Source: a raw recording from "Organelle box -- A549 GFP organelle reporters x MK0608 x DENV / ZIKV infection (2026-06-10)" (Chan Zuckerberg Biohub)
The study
Live A549 human lung adenocarcinoma cells carrying one GFP organelle marker and one mCherry virus reporter are filmed with or without dengue or Zika virus, and with MK-0608 (an inhibitor of viral genome replication) or its solvent DMSO.

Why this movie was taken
It is one of 16 fields of Zika-infected, DMSO-treated cells in well C4; companion movies show infected cells with 30 µM MK-0608 and uninfected cells with either treatment. Fields of one well may overlap and are not independent replicates. Top left: GFP-SEC61B, an endoplasmic reticulum marker (maximum projection, perhaps not the full cell depth). Top right: label-free phase, one plane. Bottom left: mCherry pAL17, a ZIKV translocation sensor; from general knowledge, not the record, such sensors are anchored in the endoplasmic reticulum and enter the nucleus once cut by the viral protease. Bottom right: merge, GFP green, mCherry magenta. Spinning-disk confocal, 0.352 µm per pixel. Four frames, at 0, 6, 12 and 18 h after the first; filming began a few hours after virus addition, dose not given. Cells can move, divide or detach unseen between frames. Gamma 0.7, fixed contrast; bright parts can saturate. No bleaching, drift or focus correction.

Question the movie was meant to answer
Do the distribution of the ER marker, the location of the virus sensor and the cells' appearance change over 18 h in Zika-exposed cells without antiviral, and if so, when and in which cells?

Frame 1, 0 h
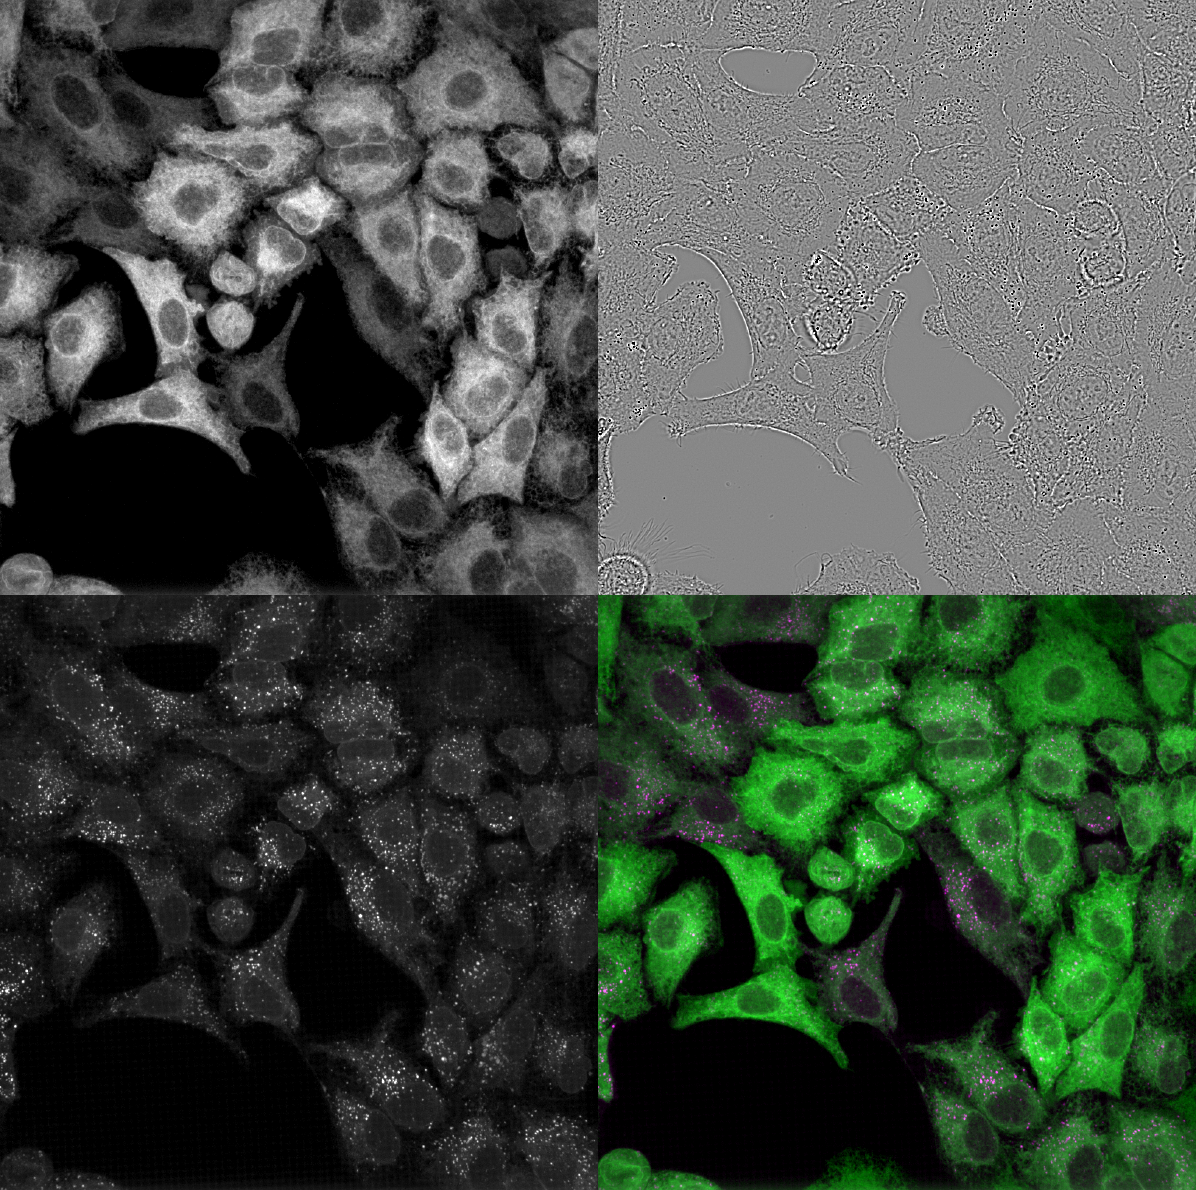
These A549 cells are epithelial-like lung cancer cells that supply the membrane factory Zika needs. The viral genome is translated at the endoplasmic reticulum (ER) into one polyprotein, which viral NS2B-NS3 and host proteases cut. Known from other work, flaviviruses then fold ER membrane into replication compartments, often gathered beside the nucleus. SEC61B, part of the translocon through which proteins enter the ER, can reveal such remodelling. The pAL17 sensor should report viral protease activity by moving from ER to nucleus. With only DMSO present, replication is not drug-blocked.

At this point the ER looks ordinary in most cells: SEC61B fills the cytoplasm as a mesh, thins toward the spread edges and outlines many nuclear envelopes. Two neighbouring cells in the middle already have SEC61B crowded beside an indented nucleus, but uninfected A549 cells of this line can look the same, so this is not yet a sign of virus. SEC61B level varies widely between cells, probably reflecting unequal expression. The sensor lies in faint cytoplasmic signal, nuclear rims and bright cytoplasmic puncta, while nuclei remain dim, so no cell shows clear translocation. The puncta are probably mCherry accumulated in lysosomes, though aggregates are possible; uninfected cells carry them too, so they do not indicate infection. Most cells are spread and attached around open gaps. A few are rounded, including two adjacent pairs that could be recent daughters or stressed cells. Virus may already have entered, but neither reporter yet identifies an infected cell.

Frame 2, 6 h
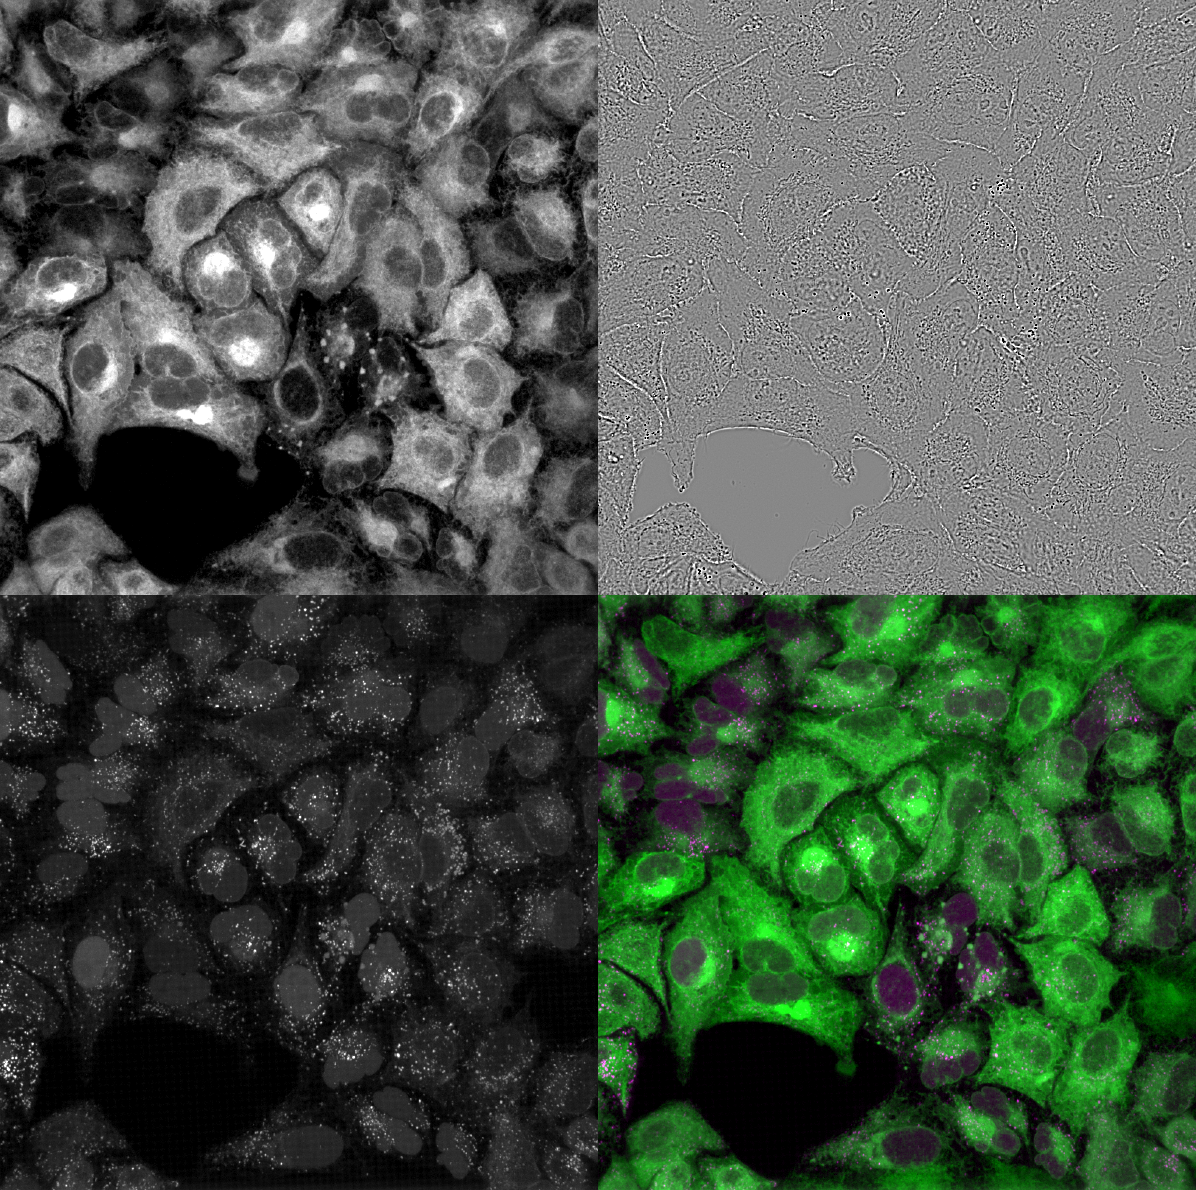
Many cells now show the two responses expected of active Zika replication: viral protease is probably releasing the sensor, and ER is being gathered beside the nucleus. pAL17 fills numerous nuclei that were dim at 0 h, while SEC61B concentrates in compact juxtanuclear masses, several pressed against indented or lobed nuclei. These masses probably contain virus-remodelled, crowded ER, though this resolution cannot show replication compartments, and local cell thickness could add brightness in projection.

The response is uneven. Some neighbours keep a mesh-like ER and dim nuclei, suggesting later or no infection. Nuclear sensor also appears in cells with little SEC61B or only a slight juxtanuclear crescent, so the two readouts do not match in degree; reporter expression may contribute. Two low-SEC61B cells with sensor-filled nuclei contain scattered SEC61B globules, perhaps fragmented or swollen ER.

Meanwhile cells have spread or moved into much of the open space, and phase shows no widespread rounding: remodelling precedes any general loss of adhesion here.

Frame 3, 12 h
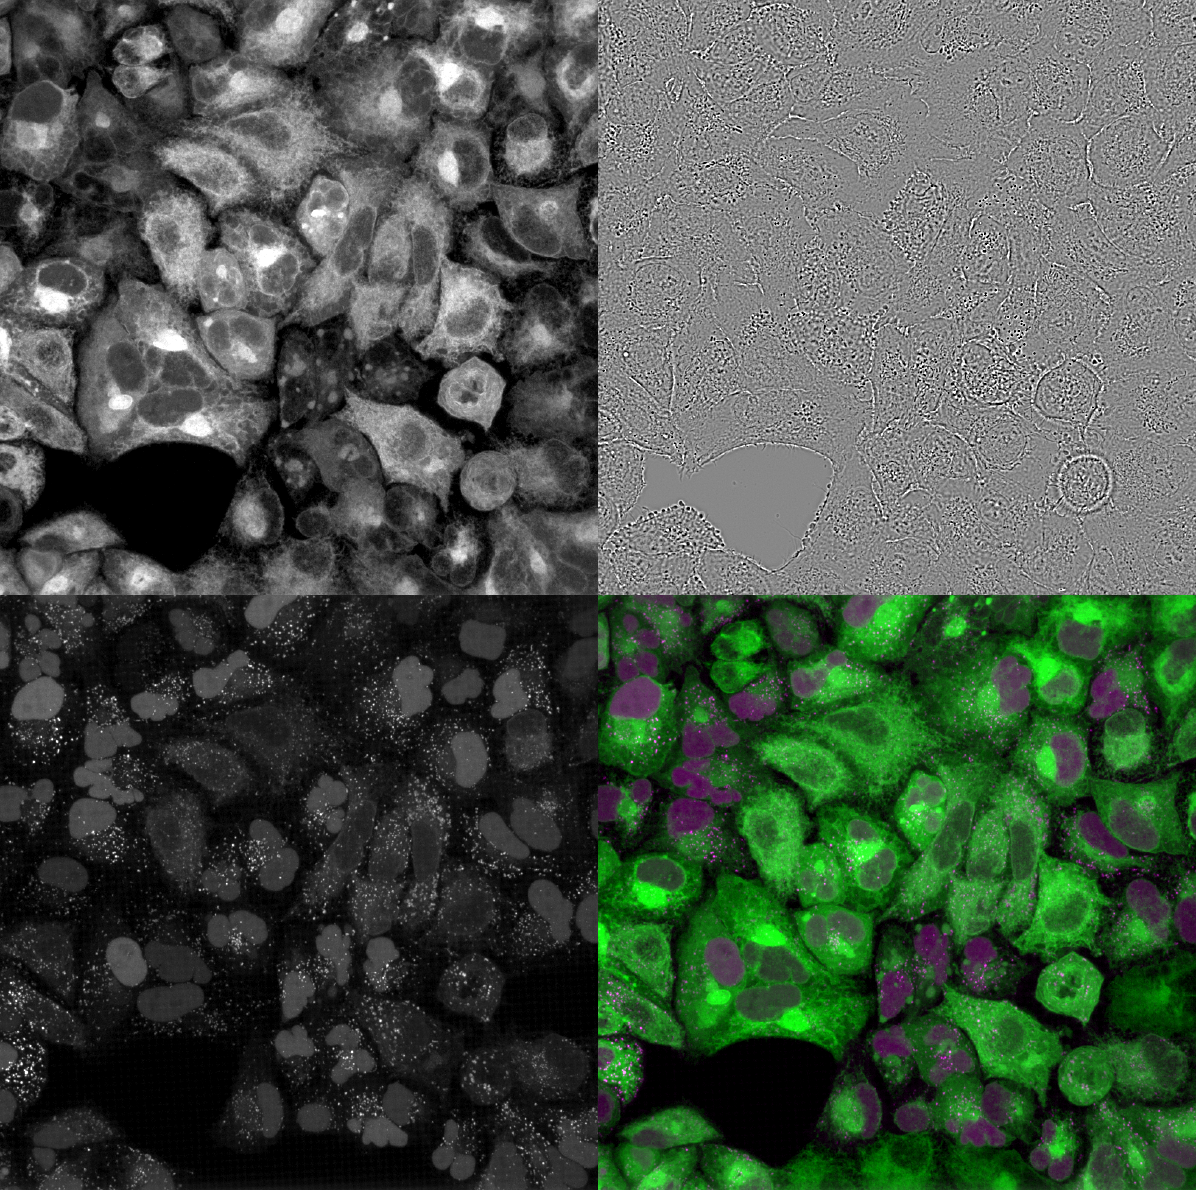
Zika replication is probably advancing both within cells and across the population: pAL17 fills more nuclei, often more strongly, consistent with continued protease cleavage of the sensor. SEC61B masses remain common and are sharply bounded, and beside them many nuclei are kidney-shaped or multilobed, as if the crowded ER were pressing into them. The low-SEC61B cells with globules remain attached, so their altered ER has not meant prompt death. In the centre, two cells with sensor-filled, lobed nuclei and bright SEC61B globules are small and compact, probably early damage.

A central group still has mesh-like ER and dim nuclei, suggesting slower or no infection. Two cells have rounded nearby; neither has a sensor-filled nucleus, and one has SEC61B excluded from an irregular central area, which fits mitosis better than virus-induced death.

At the gap edge, three cells, each with one nucleus, have crowded together until their SEC61B-filled cytoplasm looks almost continuous. Phase still shows stretches of boundary between them, and one nucleus holds clearly more sensor than the other two, so close packing or overlap is likelier than fusion. The layer remains largely attached.

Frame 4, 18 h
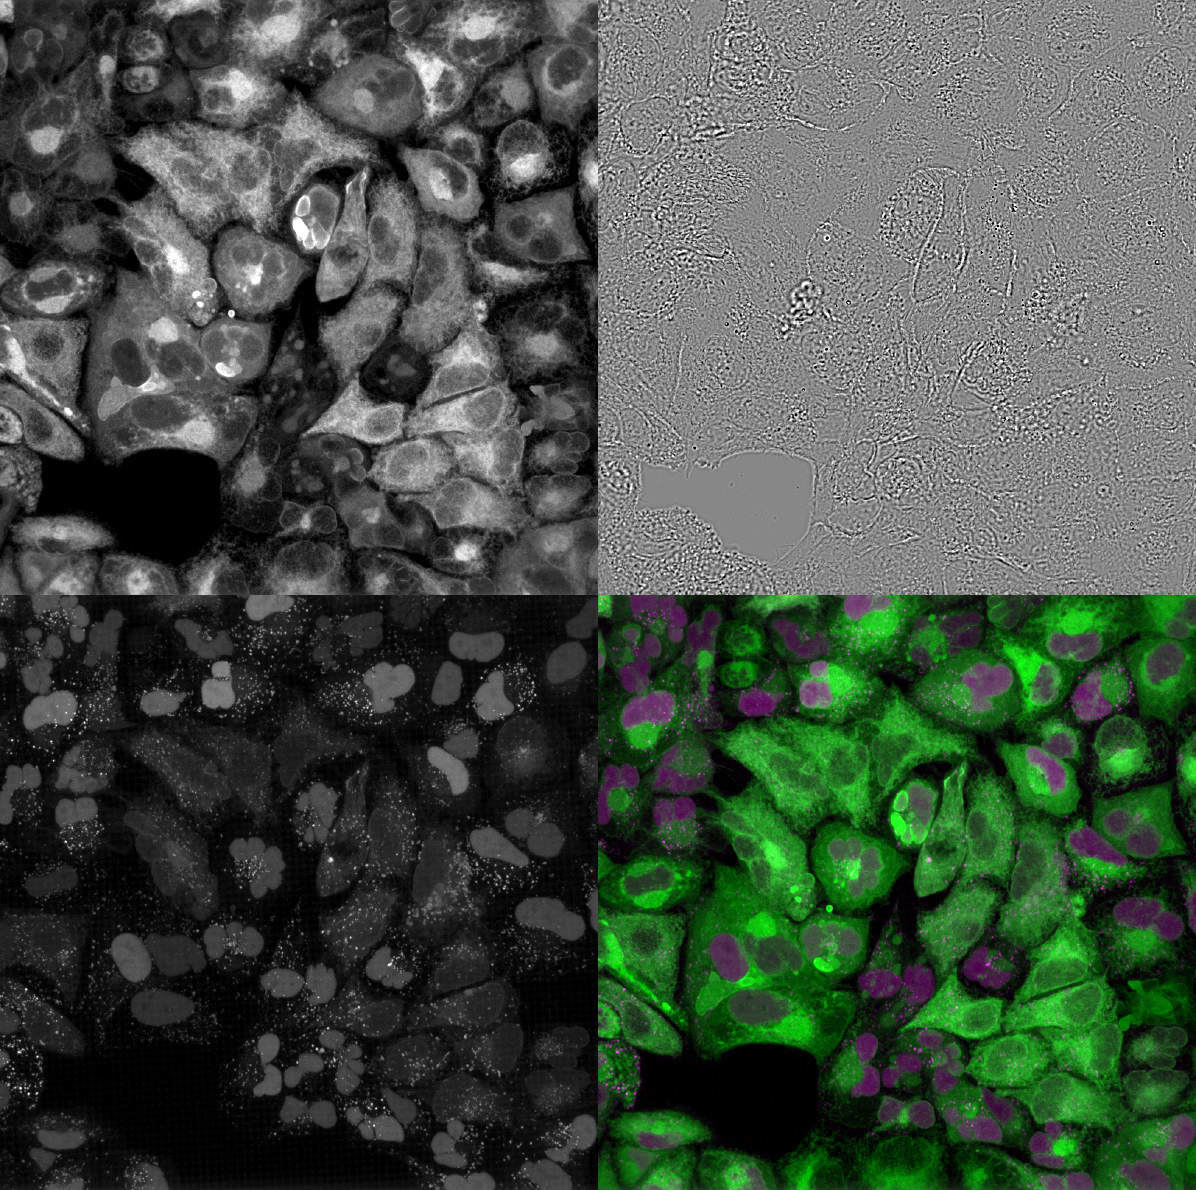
Infection now diverges into late damage and continued escape. In infected cells, remodelled ER still seems to be reshaping the nucleus: one with a large SEC61B mass at 12 h now has a rosette of sensor-filled lobes around it. In a compact neighbour the nucleus has broken into separate lobes or fragments: several bright-rimmed bodies hold sensor and so are probably nuclear pieces wrapped in SEC61B-rich envelope, beside one dense SEC61B mass with little sensor. Where a small sensor-positive cell lay at 12 h, its nucleus is gone and a refractile cluster with SEC61B-bright blebs remains, probably a cell death. Most of the layer stays attached, including low-SEC61B cells with globules.

Where the two rounded cells stood, a group of spread cells with mesh-like ER and dim nuclei now sits. Division is the likely source, supporting mitosis at 12 h, though migration could contribute. These cells appear uninfected or at an earlier stage. A dim nucleus is not always proof of escape: a cell beside them has SEC61B gathered into an oval mass yet shows no sensor even as puncta, so it probably does not express the reporter. A pair of almost sensor-free cells elsewhere has become rounded, refractile and vacuolated, and cannot be scored for the same reason.

At the gap edge, a boundary sets one nucleus apart, and the other two still differ in sensor level although their cytoplasm looks continuous, so fusion remains unproven.

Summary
Zika makes its polyprotein at the ER and, in other work, flaviviruses gather host ER into compartments beside the nucleus [PMC10754076]. The sensor pAL17 should enter the nucleus once viral protease cuts it, as shown for a similar ER-anchored reporter [PMC9640912], so the two markers report different parts of infection.

At 0 h SEC61B formed a cytoplasmic mesh in most cells, a few had ER crowded beside an indented nucleus, and nuclei were dim for sensor. By 6 h many nuclei contained sensor, and SEC61B had gathered into compact, much brighter masses beside many nuclei. By 12 h nuclear sensor was commoner and stronger, with many nuclei kidney-shaped or multilobed. By 18 h some nuclei formed rosettes around ER, one compact cell had a nucleus split into sensor-filled, SEC61B-rimmed lobes, and a small sensor-positive cell had been replaced by refractile blebs, a probable death.

Other cells kept mesh-like ER and dim nuclei. Some probably divided between 12 and 18 h, since a group of spread cells stood where two had been rounded. Most of the layer stayed attached, so here ER remodelling and probable protease activity preceded any general loss of adhesion.

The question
Yes, all three change, but unevenly. Sensor relocation and bright ER masses both appear between 0 and 6 h; six-hour gaps hide which comes first. Nuclear sensor then keeps rising to 18 h, while the area of very bright SEC61B grows little after 6 h and shrinks by 18 h. They affect many but not all cells and often coincide, yet some cells show one strongly and the other weakly, and a few seem to lack the sensor altogether. Probable damage is clearest at 18 h and limited to a few cells.

Companion fields support a Zika cause. A second infected DMSO field follows the same course. In three uninfected fields (two DMSO, one MK-0608) sensor-filled nuclei do not appear by 18 h, although some cells have lobed nuclei beside crowded ER, so that shape alone is not specific. In one infected MK-0608 field both changes are delayed, sparse at 12 h and common by 18 h. With one or two fields per condition and one well each, this is support, not proof. Which cells respond is only partly answered, because many cannot be followed confidently between frames.

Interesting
1. Nuclei lobe around gathered ER (6–18 h). Crowded ER may press on the nucleus, or forces centred on the centrosome may shape both. In other cells Zika compartments form around the centrosome inside a microtubule cage [PMC13517270], yet their movement inward did not need microtubules [PMC10754076]. The association is clear, the cause uncertain. Lamin and centrosome labels with frequent imaging, plus brief dynein or microtubule inhibition controlled for viral replication, could separate these.

2. Low-SEC61B cells carry globules and strong nuclear sensor from 6 h, yet some remain attached at 18 h. At 6 h many globules also hold some sensor, which favours an ER origin. Some cells were already dim for SEC61B at 0 h, so low expression may simply expose the globules; swollen ER or ER-phagy are alternatives. Confidence in the cause is low. Endogenous ER staining, lysosome markers and correlative electron microscopy would help.

3. Mesh-like cells persist as groups among responding neighbours, and some probably divide. They might be missed by virus, infected late, protected by interferon, or related cells sharing low susceptibility. The grouping is fairly clear in this one field, its cause speculative. Lineage tracking, viral RNA and envelope staining, and JAK inhibition could test this.

